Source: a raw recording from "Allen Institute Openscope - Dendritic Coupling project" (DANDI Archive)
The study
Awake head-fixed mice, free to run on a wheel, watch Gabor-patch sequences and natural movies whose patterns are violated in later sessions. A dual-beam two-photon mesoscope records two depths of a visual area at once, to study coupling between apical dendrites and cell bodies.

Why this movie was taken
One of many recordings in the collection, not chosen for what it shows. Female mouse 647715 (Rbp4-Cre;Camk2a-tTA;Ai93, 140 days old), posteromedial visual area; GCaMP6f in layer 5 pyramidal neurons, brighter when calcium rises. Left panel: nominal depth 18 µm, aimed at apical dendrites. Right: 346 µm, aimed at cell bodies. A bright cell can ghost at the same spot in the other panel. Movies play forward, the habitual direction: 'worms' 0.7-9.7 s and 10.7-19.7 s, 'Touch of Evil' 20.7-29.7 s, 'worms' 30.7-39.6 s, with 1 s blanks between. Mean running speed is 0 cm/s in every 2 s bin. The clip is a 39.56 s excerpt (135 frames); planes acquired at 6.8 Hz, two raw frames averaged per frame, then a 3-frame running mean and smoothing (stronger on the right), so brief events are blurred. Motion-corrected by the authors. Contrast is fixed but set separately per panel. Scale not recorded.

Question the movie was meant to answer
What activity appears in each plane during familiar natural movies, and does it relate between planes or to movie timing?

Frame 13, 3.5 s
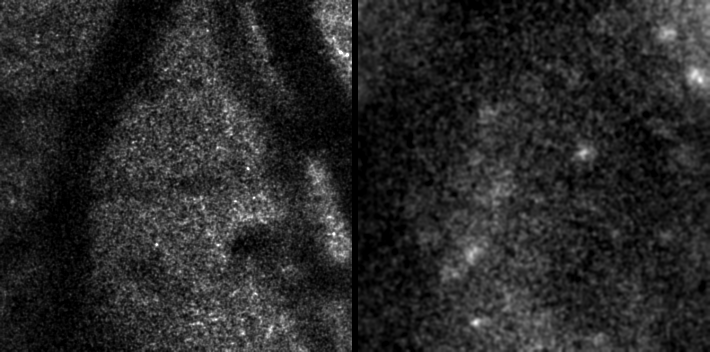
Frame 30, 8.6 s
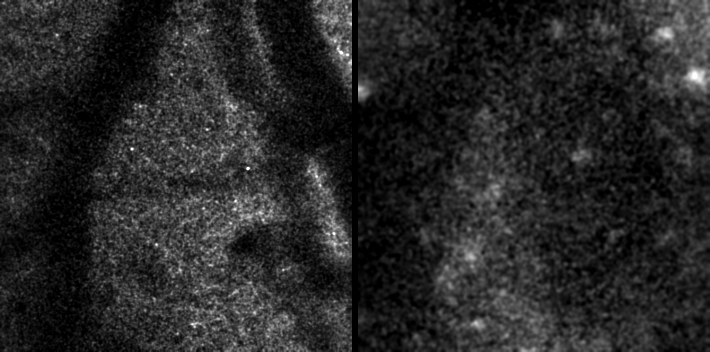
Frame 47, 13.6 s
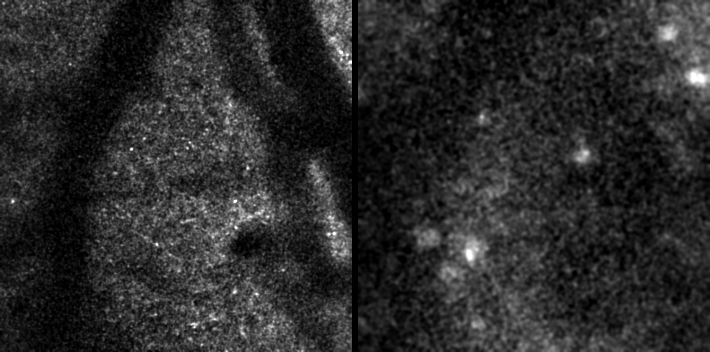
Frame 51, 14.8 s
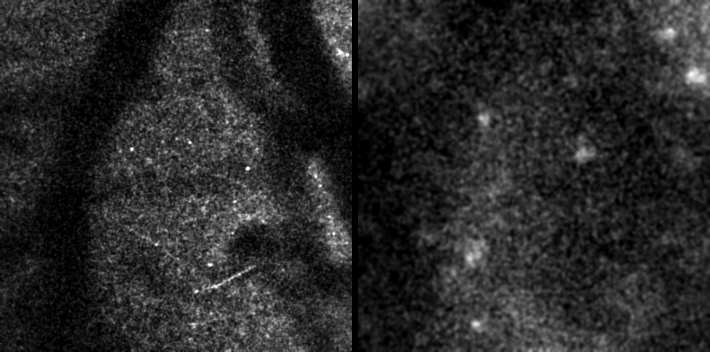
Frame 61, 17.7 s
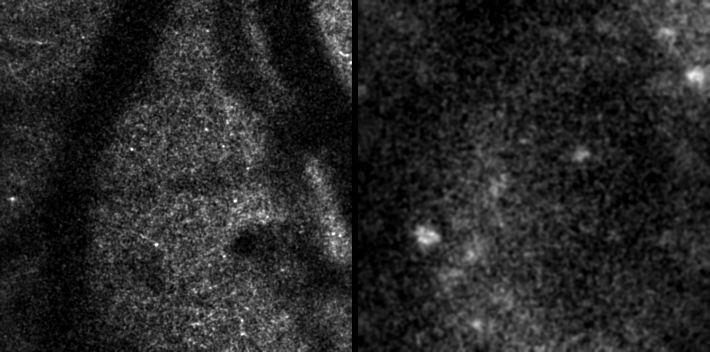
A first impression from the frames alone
One small soma may fire about 3-4 s after the first two 'worms' onsets, each time about 1 s before a tuft event, and be silent when the tuft event is missing. Frames: a faint compact spot stands at the same place at 3.5-4.4 s (about 2.8-3.7 s after onset), and clearly at 13.6-14.8 s (about 2.9-4.1 s after onset). Layer 1 branches light at 4.4 s and 14.8 s, roughly a second later each time. In the third presentation neither this soma (33.7-34.8 s) nor a branch event is clear. The notes treat the early spot and the later soma as unrelated and say that no cell repeats. Inference: this could be a movie-driven cell, or a local state that gates both the soma and the tufts on some trials. The branches differ between the two events, so the soma is probably not the parent of both. The first rise is near noise and there are only three trials.

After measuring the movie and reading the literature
Repeat response of one small neuron is unproven
One small deep neuron clearly lit up about 3 seconds into one of three showings of a film clip; its supposed response in an earlier showing is weak, starts beside the cell and peaks after the surface-branch event, so neither a film-driven response nor a warning of the surface event is established.

The test that would settle this, the soma's trace across all 'worms' repeats of the session, cannot be run here: the clip holds three. Within it the soma fires clearly in one of three, weakly in one and not in one. The claimed order before tuft events holds in one of two.

Layer 5 cells in this quiet mouse fire sparsely. In the second showing a small soma rises abruptly at 13.6 s and stays up to about 15.1 s, at template z of 6-11. Layer 1 branches follow from 14.8 s, with the largest set at 15.4-15.9 s. In the third showing the site is silent, and an event of the first showing's size would have shown modestly.

The first showing is less secure. Something brightens between 3.5 and 5.9 s, stronger than about 96% of random places reach. But the early part, the part that would precede the tuft event, lies 8.5 px from the later soma, an error noise gives in 2.3% of injected tests. Only from 4.4 s does the signal sit on the soma. By time centroid the soma leads by 0.7-1.2 s in the second showing and lags by 0.27 s in the first. A further rise at 7.4-7.7 s has no clustered tuft event.

Chance suffices for the movie timing: p=0.23 for the coincidence, and a 31% chance that some cell among 13 would match it. One result goes the other way. The soma correlates with later layer 1 activity beyond all circular shifts, alone among 13 cells. The soma was chosen after looking, and with the second showing blanked p rises to 0.17. Weak layer 1 patches do occur in the third showing, but at the panel edge and right-hand strip.

The field was filmed again 12 and 15 days later. At the best candidate site two altered 'worms' showings gave no response at this phase, and the lead test failed in both movies. Identity is uncertain and the mouse ran, so this is a weak negative.

Smoothing and the 3-frame mean could merge a neighbour into the soma and blur onsets by about 0.3 s, but could not make the second event.

No source report was found. Sparse, gain-variable movie episodes are known (PMC8397750), as are somatic events that miss the tuft (PMC6974354). Neither gating nor parentage was tested; different branch sets argue against a common parent, by inference. Verdict: one true soma event, one doubtful partner, no support for gating.

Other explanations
These are not all exclusive.
(a) Unreliable movie-driven cell near 3-4 s: about 20%. For: shared phase 4.1 s after onset; gain-variable episodes are known. Against: p=0.23, 1 clear response of 3, the extra rise at 7.4-7.7 s, no response to altered 'worms'. Three trials cannot exclude it.
(b) The early spot (3.5-4.1 s) is a neighbouring cell, process or neuropil: about 75%, compatible with the main explanation. For: 8.5 px shift, rarely produced by noise (2.3%), and the two-source fit. Against: low signal, overlapping footprints.
(c) A state gating soma and tuft: about 5%. For: trial 2 order and the circular-shift result. Against: trial 1 order reversed, rise at 7.4-7.7 s without a tuft event.
(d) Soma is the parent of both tuft events: about 3%. Different branch sets; a ~1 s somatic lead is too long for back-propagation (established knowledge). Not tested by tracing.
(e) Motion, crosstalk or display artefact for the trial 2 soma: under 2%. Smoothing and the 3-frame mean could blur the early spot into the soma and spread onsets by about 0.3 s; they cannot create the trial 2 event.

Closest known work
PMC8397750 (opened passages), nearest: V1 layer 2/3 responses to repeated natural movies are sparse, time-locked episodes whose gain varies across trials and weeks. Same: a cell may respond at a fixed movie time on some trials only. Differs: layer 2/3 of V1, many repeats, no dendrites.
PMC6974354 (opened passages): layer 5 V1; almost all tuft events are seen in the soma, about 40% of somatic events attenuate before the tuft. Same: soma events without tuft events are ordinary. Differs: identified same-neuron compartments, gratings or darkness.
PMC10192216 (opened passages): related OpenScope project, same mouse lines, V1, one plane per mouse.
PMC10860604 (not opened): soma and apical dendrite responses to pattern violations.
PMC13612898 / PMC13277889 (not opened): tuft spikes in premotor cortex with multiphasic synaptic activity. A lead only.
Left as new: nothing established. Only the unproven order between one soma and other cells' tufts would be new.

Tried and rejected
Motion, bleaching, repeated frames (none relevant). Ghost between panels (nothing convincing). Trial correlations: c12=0.43, c13=-0.07, c23=-0.23, p=0.42 for all three and 0.14 for the first two; another cell, (63,234), scored better (c12=0.75, p=0.005 and 0.04, uncorrected for 11 cells), though the conjunction test for that cell gave p=0.82. Branch mask in the deep plane: within the null. Running mean partly inverted. Registration works for bright cells; the dim soma stays uncertain. My first draft called the weak layer 1 patches comparable to the negative control; a check shows they exceed it, so that was corrected. It also used the 0-0.9 s branch event against gating; that is dropped because the clip begins there.

